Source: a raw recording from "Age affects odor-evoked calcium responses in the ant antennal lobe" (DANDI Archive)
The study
The authors image odour responses in the antennal lobe of living clonal raider ants (Ooceraea biroi) and ask whether odour coding differs between young, nurse-like workers (about two weeks old) and older, forager-like workers (about two months old). Ants received one of five general odorants, one of two alarm pheromones, or paraffin oil solvent.

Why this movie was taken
It is one of many trials in that collection, not chosen for what it shows. A 61-day-old clonal line B worker received 48% 3-hexanone, a general odorant, triggered from 2.4 to 7.4 s. GCaMP6s in Orco-positive olfactory sensory neurons reports calcium in their axons in the glomeruli. Right antennal lobe; up is lateral, right anterior (the picture may be rotated or mirrored). Top row: mean of 4 planes 25-70 µm deep; bottom: 4 planes 85-130 µm. Left: fluorescence; right: dF/F against the first 3 volumes (dark grey no change, brighter a rise, black a fall). 40 volumes, 1.21 s apart, 0-47.18 s; 0.385 µm per pixel. Only 8 of 33 planes are used, so some glomeruli are missed. Planes were aligned in x and y only; depth motion can cause flicker or bright and dark mottling, and bleaching slow dimming.

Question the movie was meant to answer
Does fluorescence in the antennal lobe change around the 3-hexanone stimulus in this older ant, and if so where, when and for how long?

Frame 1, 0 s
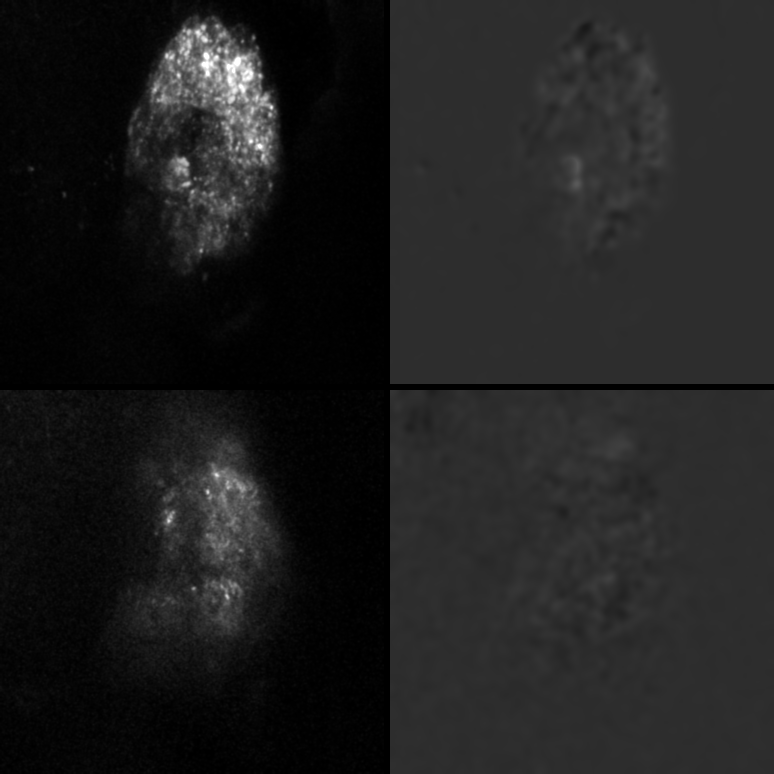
The right antennal lobe is at rest, about 2.4 s before the valve is triggered. Orco-positive olfactory sensory neurons have their cell bodies in the antenna and send axons into this lobe, where terminals bearing the same receptor generally converge on one glomerulus. When an odorant opens receptor-Orco channels, the neurons spike, calcium enters their terminals, and GCaMP6s brightens. The signal therefore reports sensory input, before local interneurons and projection neurons pass it on. Ants have hundreds of glomeruli; the trial asks which of those sampled here 3-hexanone recruits in a 61-day-old worker, and for how long.

Resting GCaMP6s already outlines the axon terminals, densest and most punctate in the lateral and anterior superficial lobe. A darker core probably holds few labelled terminals, and at its medial margin, in the posterior half of the lobe, sits one compact bright glomerulus. Deeper terminals look dimmer and blurred, partly because tissue scatters light. Brightness here mixes indicator amount, axon density and resting calcium, so it does not rank activity.

dF/F is nearly flat, as expected because this volume belongs to its own baseline. The compact glomerulus is slightly above that average, which could be spontaneous activity or slight movement, but cannot be a response to an odour not yet delivered.

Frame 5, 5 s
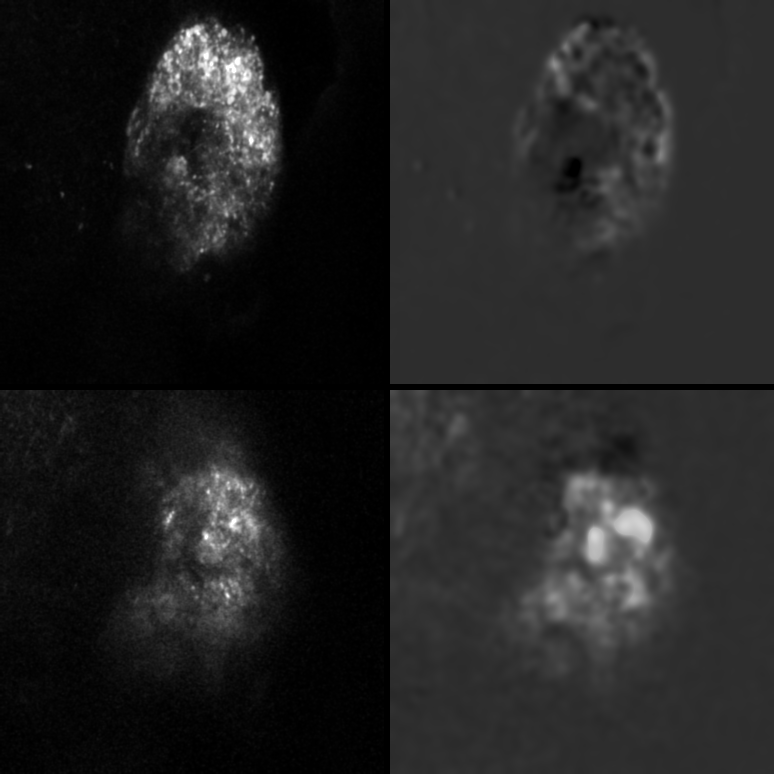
Olfactory sensory neurons are now responding to 3-hexanone, and the strongest input reaches two compact sites in the deep lobe. Terminals near its anterior side brighten first, by about 65% at 3.6 s, 1.2 s after the trigger. By 4.8 s they have more than doubled in raw fluorescence, and a second site just posterior and slightly medial, only faint one volume earlier, has doubled too. Their compact shapes, roughly 10 µm across, suggest one or a few glomeruli each, where receptor-Orco current drives spikes and calcium entry into terminals. The later site may have less sensitive receptors, but 1.2 s sampling and odour build-up at the antenna limit that inference.

Deep terminals around them rise more weakly, perhaps from broader recruitment, scattered light or movement. Superficially, most of the change is mixed bright and dark edges that suggest a shift in depth, but one patch just anterior to the compact glomerulus has risen by nearly half, and may be real input. The compact glomerulus falls about a quarter below baseline. Movement could explain this, because it had already swung by a similar amount between the first two volumes, before any odour; suppressed firing or presynaptic inhibition remains possible.

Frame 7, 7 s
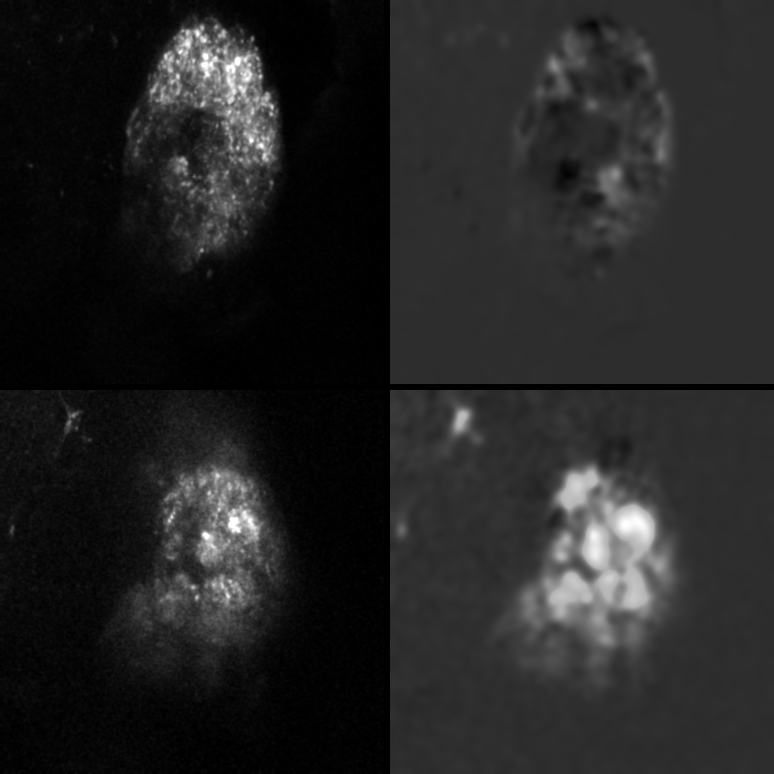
3-Hexanone is still being delivered at 7.3 s, and it now drives olfactory sensory axons in a wider set of deep glomeruli. The two early sites keep rising and remain strongest, at about three times their resting fluorescence. The weak surrounding signal has resolved into distinct compact patches, one near the lateral edge and others medial to the early pair, separated by darker gaps. This pattern favours real recruitment over scattered light for much of that earlier rise. As odour builds at the antenna, less sensitive receptor types may be reaching threshold, although slow GCaMP6s accumulation could also make weak inputs visible late. The stepwise growth gives no sign yet that adaptation or presynaptic inhibition has overtaken excitation.

Most superficial terminals do not join in, but the patch just anterior to the compact glomerulus does: it climbs smoothly with the deep lobe, now about 80% above rest, so some receptor types projecting at this depth, or glomeruli reaching up from below, are probably recruited too. A branched structure outside the lobe, possibly a trachea, gradually brightens, probably because the tissue is moving in depth. The compact glomerulus's dip has weakened and shifted, making movement likelier than inhibition.

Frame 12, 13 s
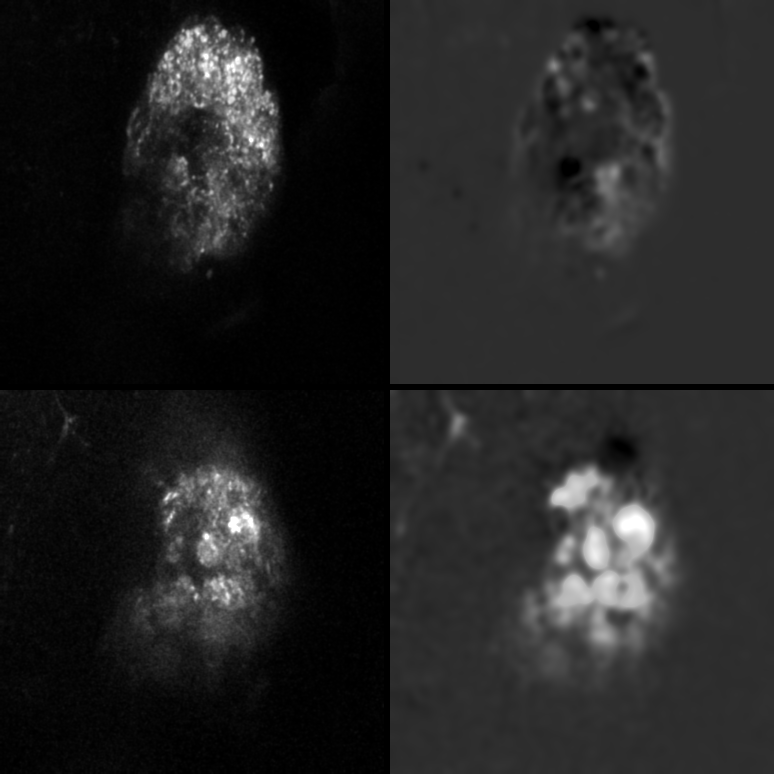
Olfactory sensory terminals keep high calcium for almost 6 s after the valve closed, so the response outlasts the 3-hexanone command. Input to nearly every recruited site peaked together at about 10 s, some 2 s after closure, and recruitment has stopped spreading. The anterior early site has hardly declined since. Its posterior neighbour has already lost about a fifth of its peak, and the medial patches and the faint fringe are also slightly lower. GCaMP6s usually halves within about 2 s once mouse neurons fall quiet (PMC4177405), so its decay alone would not hold the anterior plateau. Lingering odour at the antenna or continued firing is likelier, and the most sensitive receptor types would then switch off last. Indicator saturation could also hide an early fall at the brightest site.

At the posterior tip of the lateral-edge patch, a compact bead of terminals brightened abruptly between 7 and 8.5 s, later than its surroundings, so it may have moved into the sampled planes.

Superficially, the patch anterior to the compact glomerulus peaks with the deep lobe at about twice its resting level and is now easing. The compact glomerulus's dip deepens again, most at 10 s, which keeps inhibition open. A lasting depth shift is still plausible: a dark patch has lain beyond the deep lobe's lateral edge since 3.6 s, though the branched structure outside is fading back after its peak at 8.5 s.

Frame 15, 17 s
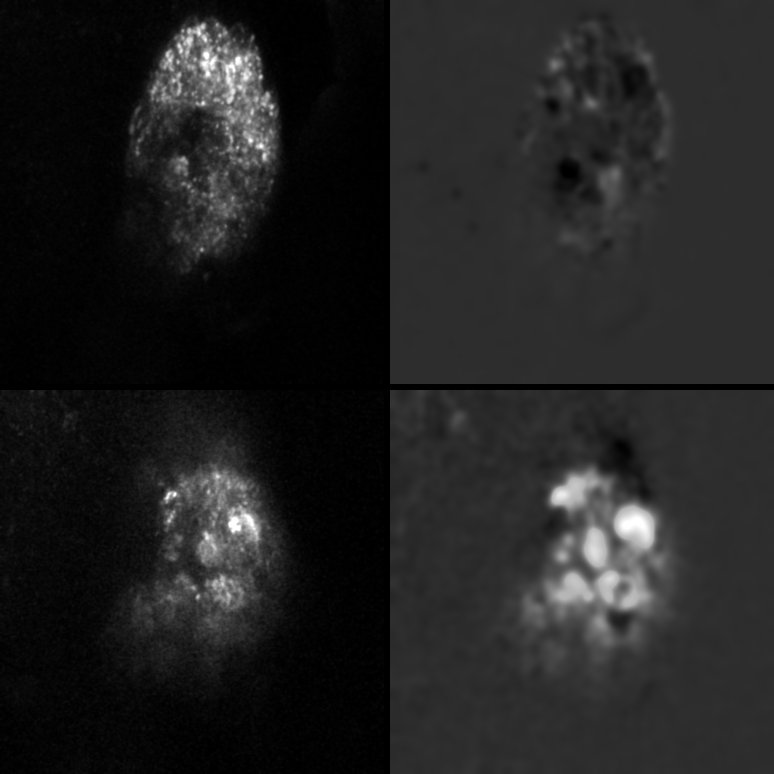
Calcium is now ebbing from most of the recruited olfactory terminals, while the strongest deep input stays active about 9.5 s after the valve closed. Only the anterior early site barely changes. Its posterior neighbour is down to about two thirds of its 10 s peak, the broad patch along the lateral edge is falling at a similar pace, and the two larger medial patches shrink back into separate domains. The faint medial fringe loses most, to about a third of its peak. Receptor types near threshold probably lose their drive first as 3-hexanone clears from the antenna, while sensitive ones keep firing. Saturated GCaMP6s could exaggerate that difference.

One medial patch now shows a low-response centre inside a bright rim. Perhaps a poorly tuned glomerulus sits among responding ones, or input is uneven within one glomerulus, but the changing depth prevents a choice. The compact bead at the lateral-edge patch's posterior tip stays bright while the terminals around it fade, which a receptor response would explain less simply than a shift.

The superficial rise anterior to the compact glomerulus has fallen to about half its peak, in step with the deep lobe. The compact glomerulus's dip eases around 16 s and is slightly deeper by 17 s as the surrounding mottling also shifts, so movement again looks likelier than steady inhibition.

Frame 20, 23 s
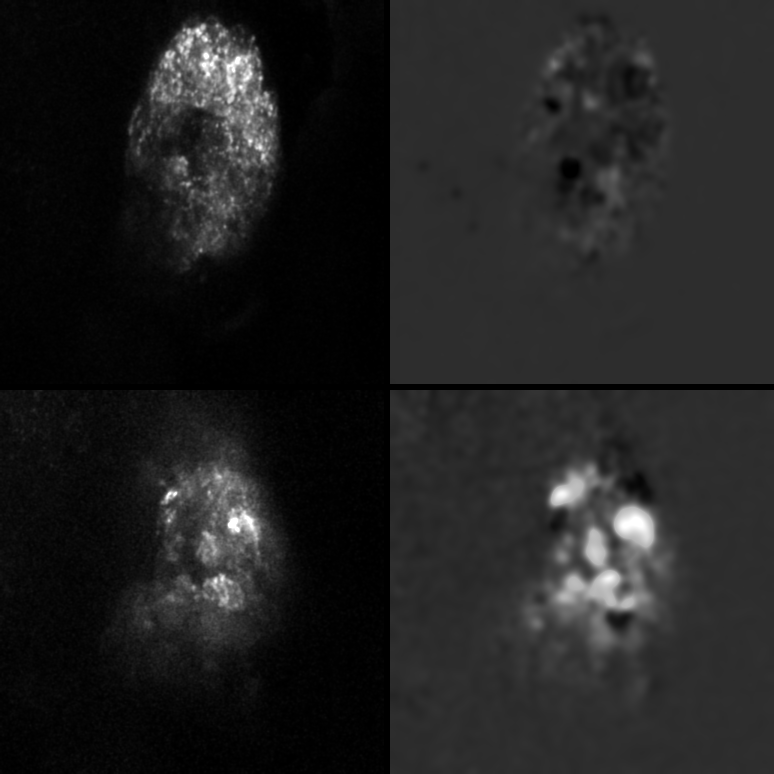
Olfactory sensory input in the deep lobe is returning toward rest at different rates, and the two early sites keep drawing apart. The anterior one stays near its plateau almost 16 s after the valve closed, while its posterior neighbour dims and narrows, passing half of its peak at about 22 s. The posterior medial patch and the medial fringe are weaker, and the broad patch along the lateral edge is slowly losing ground. Because all these terminals carry the same indicator, unequal decay fits receptors that differ in sensitivity or shut-off as residual 3-hexanone probably clears. Saturation could still hide an early decline at the anterior site.

The compact bead at the tip of the lateral-edge patch goes the other way and is brighter at 23 s than when the odour response peaked. A late rise in one small spot, among fading neighbours, fits terminals shifting into the sampled planes better than odour drive.

The bright rim in the anterior medial patch has opened on one side, so it may have been adjoining domains rather than one ring-shaped glomerulus, though depth shift can also reshape it.

Superficially, the dip stays confined to the compact glomerulus while nearby mottling eases. That keeps suppressed input possible, but other fixed dark spots persist too. In the deep lobe, the dark patch beyond the lateral edge fades by 23 s as another deepens close beside the anterior site, so the tissue is still moving.

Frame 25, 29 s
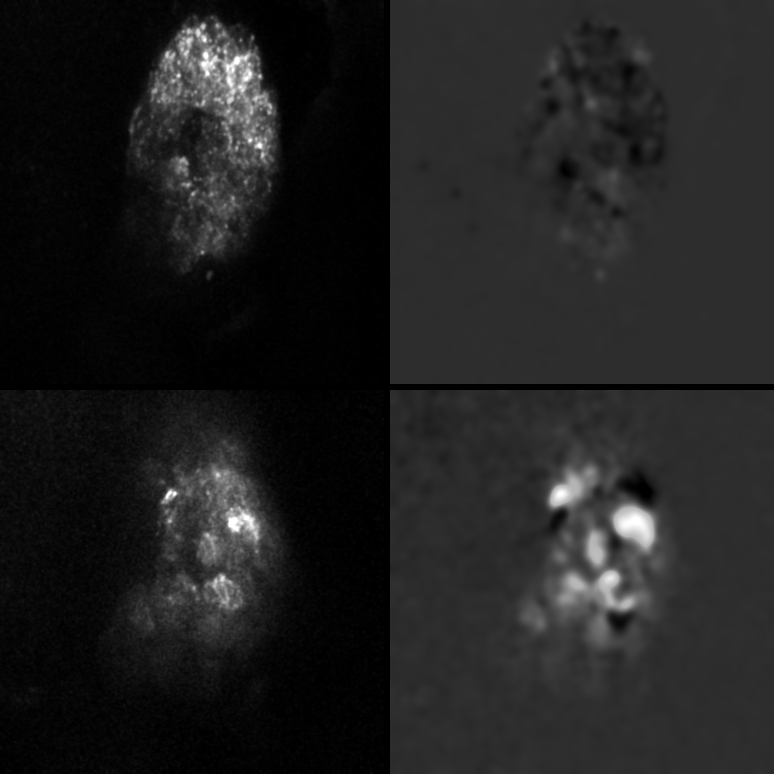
Calcium is falling only slowly in the olfactory axon terminals, and the anterior early site remains close to its plateau nearly 22 s after the valve closed. Its posterior neighbour narrows and dims further, to little more than a third of its peak, and the posterior medial patch is below half of its own. GCaMP6s decay alone should be much faster, so continued receptor drive is likely in the persistent inputs, from lingering odour or slow shut-off after binding. Prolonged responses have also been imaged in fly sensory axons after odour pulses that ended sharply (PMC5960692), so lingering odour need not be the whole cause.

The compact bead at the lateral-edge patch reaches its brightest level, between 24 and 28 s, while the band around it keeps fading. It peaks about 15 s after the other sites, so its brightness is probably displaced tissue rather than input.

The anterior medial rim nearly closes at 25 s and then reopens into a hook, so I trust its shape less as evidence of separate domains. Superficially, the compact glomerulus's dip almost vanishes at 27 s as the surrounding mottling rearranges, then returns and is weaker by 29 s. That favours movement over sustained inhibition. The dark area lateral to the strongest deep site persists but changes width, so suppressed input there is also unproven.

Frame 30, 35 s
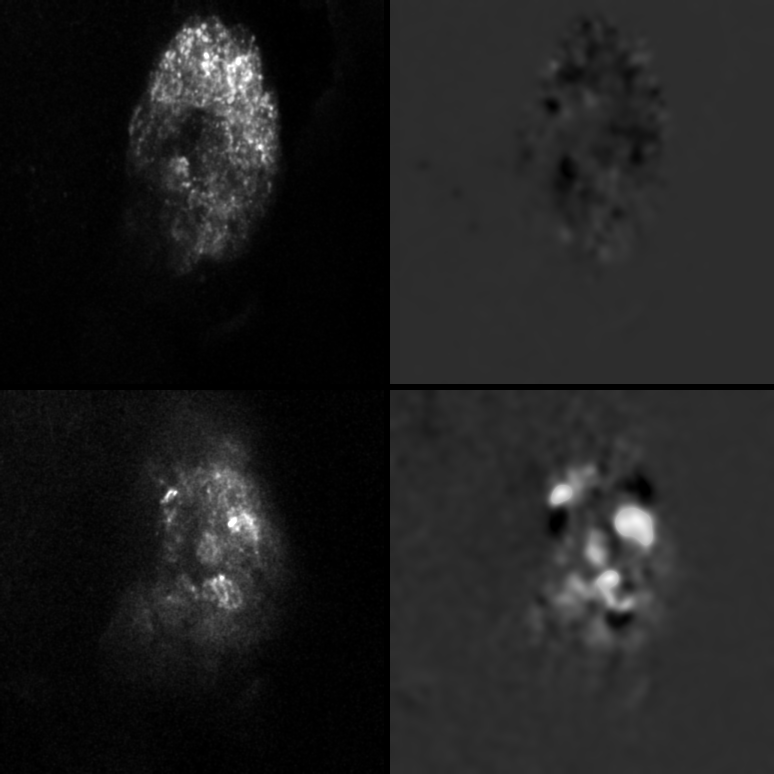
Olfactory sensory terminals are still recovering at different speeds, and the anterior early site has now left its plateau: nearly 28 s after the valve closed it has lost roughly a third of its peak signal, most of that since 29 s. Its posterior neighbour is down to about a quarter, the posterior medial patch breaks into faint remnants, and the weak posterior-medial fringe is almost back to baseline. Such uneven recovery under a shared indicator still fits residual 3-hexanone, or slow receptor shut-off, sustaining only some inputs. The start of decline at the strongest site could mean that its drive has finally weakened, or that GCaMP6s has come out of saturation.

The anterior medial hook persists, and its brightest end has not declined at all from its level at 10 s. That end and the compact bead at the lateral-edge patch both lie beside dark areas, and the one next to the bead deepens, most at 34 s. Paired gains and losses suggest a lasting tissue shift, which may prolong part of the apparent response at both.

Superficially, the compact glomerulus's dip nearly vanishes again at 33 s with rearranged mottling, then returns, further favouring movement over inhibition. The patch anterior to it is almost back to rest, and no new superficial input appears.

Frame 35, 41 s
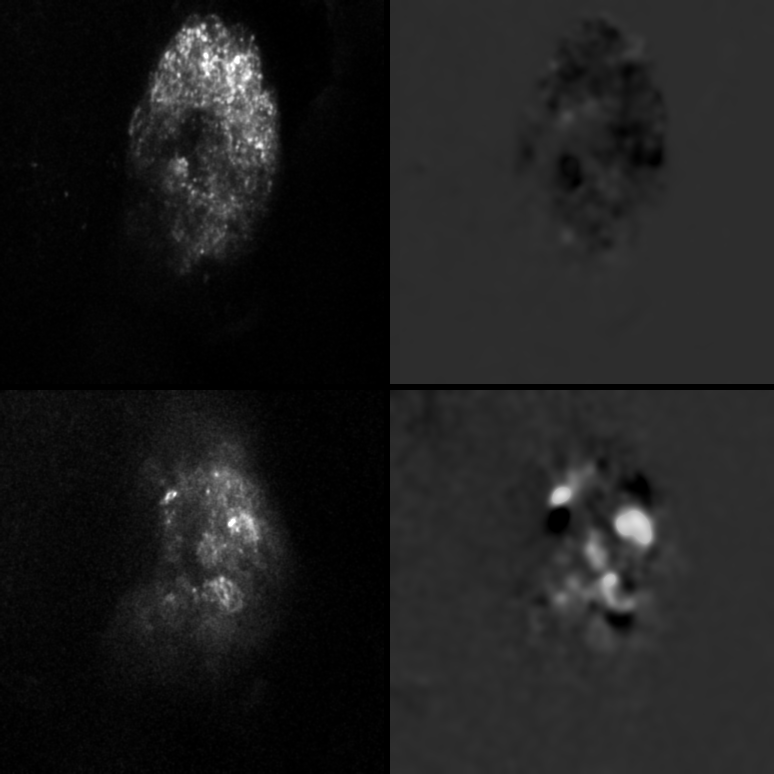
Sensory input to the deep lobe keeps subsiding, now including the strongest site: almost 34 s after the valve closed, the anterior early terminals are still more than double their resting fluorescence, but they have lost about a fifth of what they had at 35 s. Its posterior neighbour falls to about a fifth of its peak, and the posterior medial patch thins to scattered remnants. No recovered site reactivates, so this looks like a slow tail of the original response, probably maintained by residual 3-hexanone or slow receptor shut-off, with a lasting tissue shift perhaps adding to it.

The hook's bright end drops within a single volume at 41 s, faster than anything else in this tail, so movement rather than lost drive is the likely cause. The hook overlies a beaded loop about 15 µm across in raw fluorescence, so it may be part of one glomerulus whose axon terminals lie mainly in its outer rim, as in honeybee glomeruli (PMC4148592). Movement could hide part of that rim.

The dark spot beside the compact lateral bead grows to roughly half its resting level while the bead stays bright, a pairing that displacement explains well. Superficially, the compact glomerulus's dip becomes a dark ring with a lighter centre, a shape that displacement explains more easily than uniform inhibition.

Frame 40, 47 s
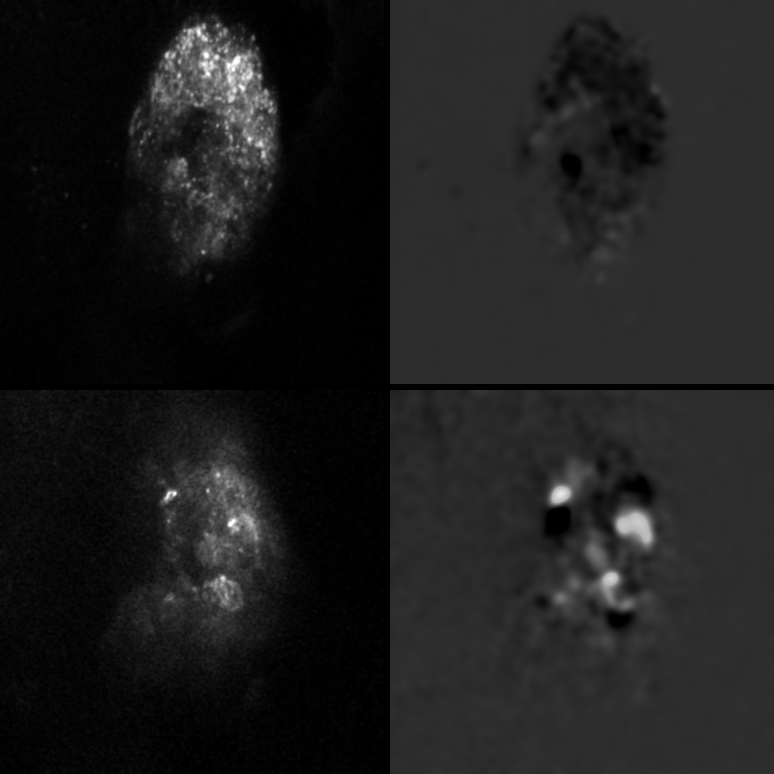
The strongest 3-hexanone input continues its decline and has not recovered by the end of the recording, almost 40 s after the valve closed. The anterior early site passes half of its peak at about 42 s and ends near 40%, its dF/F patch shrinking from its medial side, so drive or residual calcium is probably falling in part of that terminal field. A small depth shift could trim it too. Its posterior neighbour is now faint, at about a tenth of its peak, the posterior medial patch is down to scattered traces, and the hook has faded mostly to one bright end. The broad lateral-edge band has nearly gone, while the compact bead at its tip hardly changes beside its large dark partner, behaviour that fits displaced tissue better than a decaying odour response.

Superficially, the compact glomerulus's dip is deep at 42 s, eases at 44 s and is strong again by 47 s, too erratic for steady inhibition. The superficial lobe as a whole is now about 12% below baseline, probably from bleaching or depth drift, so the late dark mottling there is not good evidence of inhibition.

In this ant, then, 3-hexanone probably recruited several deep glomeruli and a small superficial patch, starting within about 1.2 s of the trigger, with unequal, very slow recovery. One trial in one older ant says nothing about an age effect.

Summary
Receptor-Orco channels make antennal sensory neurons spike when they bind odorant, and GCaMP6s reports the resulting calcium in their axon terminals, the antennal lobe's sensory input. At 0 s the lobe was at rest. By 3.6 s, about 1.2 s after the trigger, terminals at an anterior site in the deep lobe had responded. A posterior neighbour followed by 4.8 s, and by 7.3 s several medial and lateral patches had joined. Nearly all sites peaked together at about 10 s, some 2 s after the valve closed, with the two early sites at about three times their resting fluorescence or more. They then parted. The posterior site and most medial terminals declined from 10 s and were near half of peak by 22-24 s, probably because their receptors lost drive first as odour cleared. The anterior site held near plateau to about 29 s, passed half of peak at about 42 s and was still clearly raised at 47 s. Most superficial terminals did not join, but one patch anterior to the compact superficial glomerulus doubled and recovered by about 41 s. The compact glomerulus showed an erratic dip, better explained by movement than by inhibition. Depth movement also left bright and dark pairs in the deep lobe; one bead at the lateral edge appeared late and never faded, so some late signal is not calcium.

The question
Yes. Fluorescence rises in the deep lobe during the 3-hexanone command, strongest at two neighbouring compact sites and more weakly in medial and lateral patches. It begins by 3.6 s, has spread by 7 s, peaks near 10 s, fades unevenly to 47 s, and has not fully recovered almost 40 s after valve closure. One small superficial patch follows the same course; other superficial changes are small and mixed with movement. A second 3-hexanone trial in this ant gave a similarly wide, slow deep response, and two other older ants responded more weakly. An ethanol trial in this ant gave no comparable deep rise, so valve opening or movement alone does not explain it. Tissue shift and possible indicator saturation distort the tail, and unsampled planes could hide other glomeruli. I compared no young ant given 3-hexanone and no solvent trial, so neither an age effect nor a solvent contribution can be judged.

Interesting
1. Neighbouring sites recover differently: the anterior early site ends near 40% of its peak, its posterior neighbour near 10%. In this ant's second 3-hexanone trial an anterior site was again the slowest to recover. Their receptors may differ in sensitivity or shut-off. I am confident of the difference, less of its cause: GCaMP6s halves within about 2 s in mouse neurons (PMC4177405), too fast to explain the tail, and fly sensory axons can outlast sharply ended odour pulses (PMC5960692). Photoionisation recording of odour at the antenna, with a concentration series and antennal recordings, would separate lingering odour from slow receptors.

2. A medial glomerulus appears as a beaded loop in raw fluorescence, clearest from about 20 s on. Sensory terminals may occupy mainly its rim, as in honeybees (PMC4148592), leaving the core to other neurites. Confidence is moderate, since movement changes its outline. Fixed high-resolution stacks with synaptic and projection-neuron labels would test this.

3. A branched structure outside the lobe, possibly a trachea, brightens from about 4 s, peaks at 8.5 s and has faded by 23 s, so tissue moved during the odour period. A similar structure brightened between 3.6 and 5 s in this ant's second 3-hexanone trial and in its ethanol trial, so the movement is probably tied to stimulus delivery or the ant's reaction to it, not to this odour. Confidence in that link is moderate, from three trials. Solvent trials with body-movement video and a calcium-insensitive marker would test it.

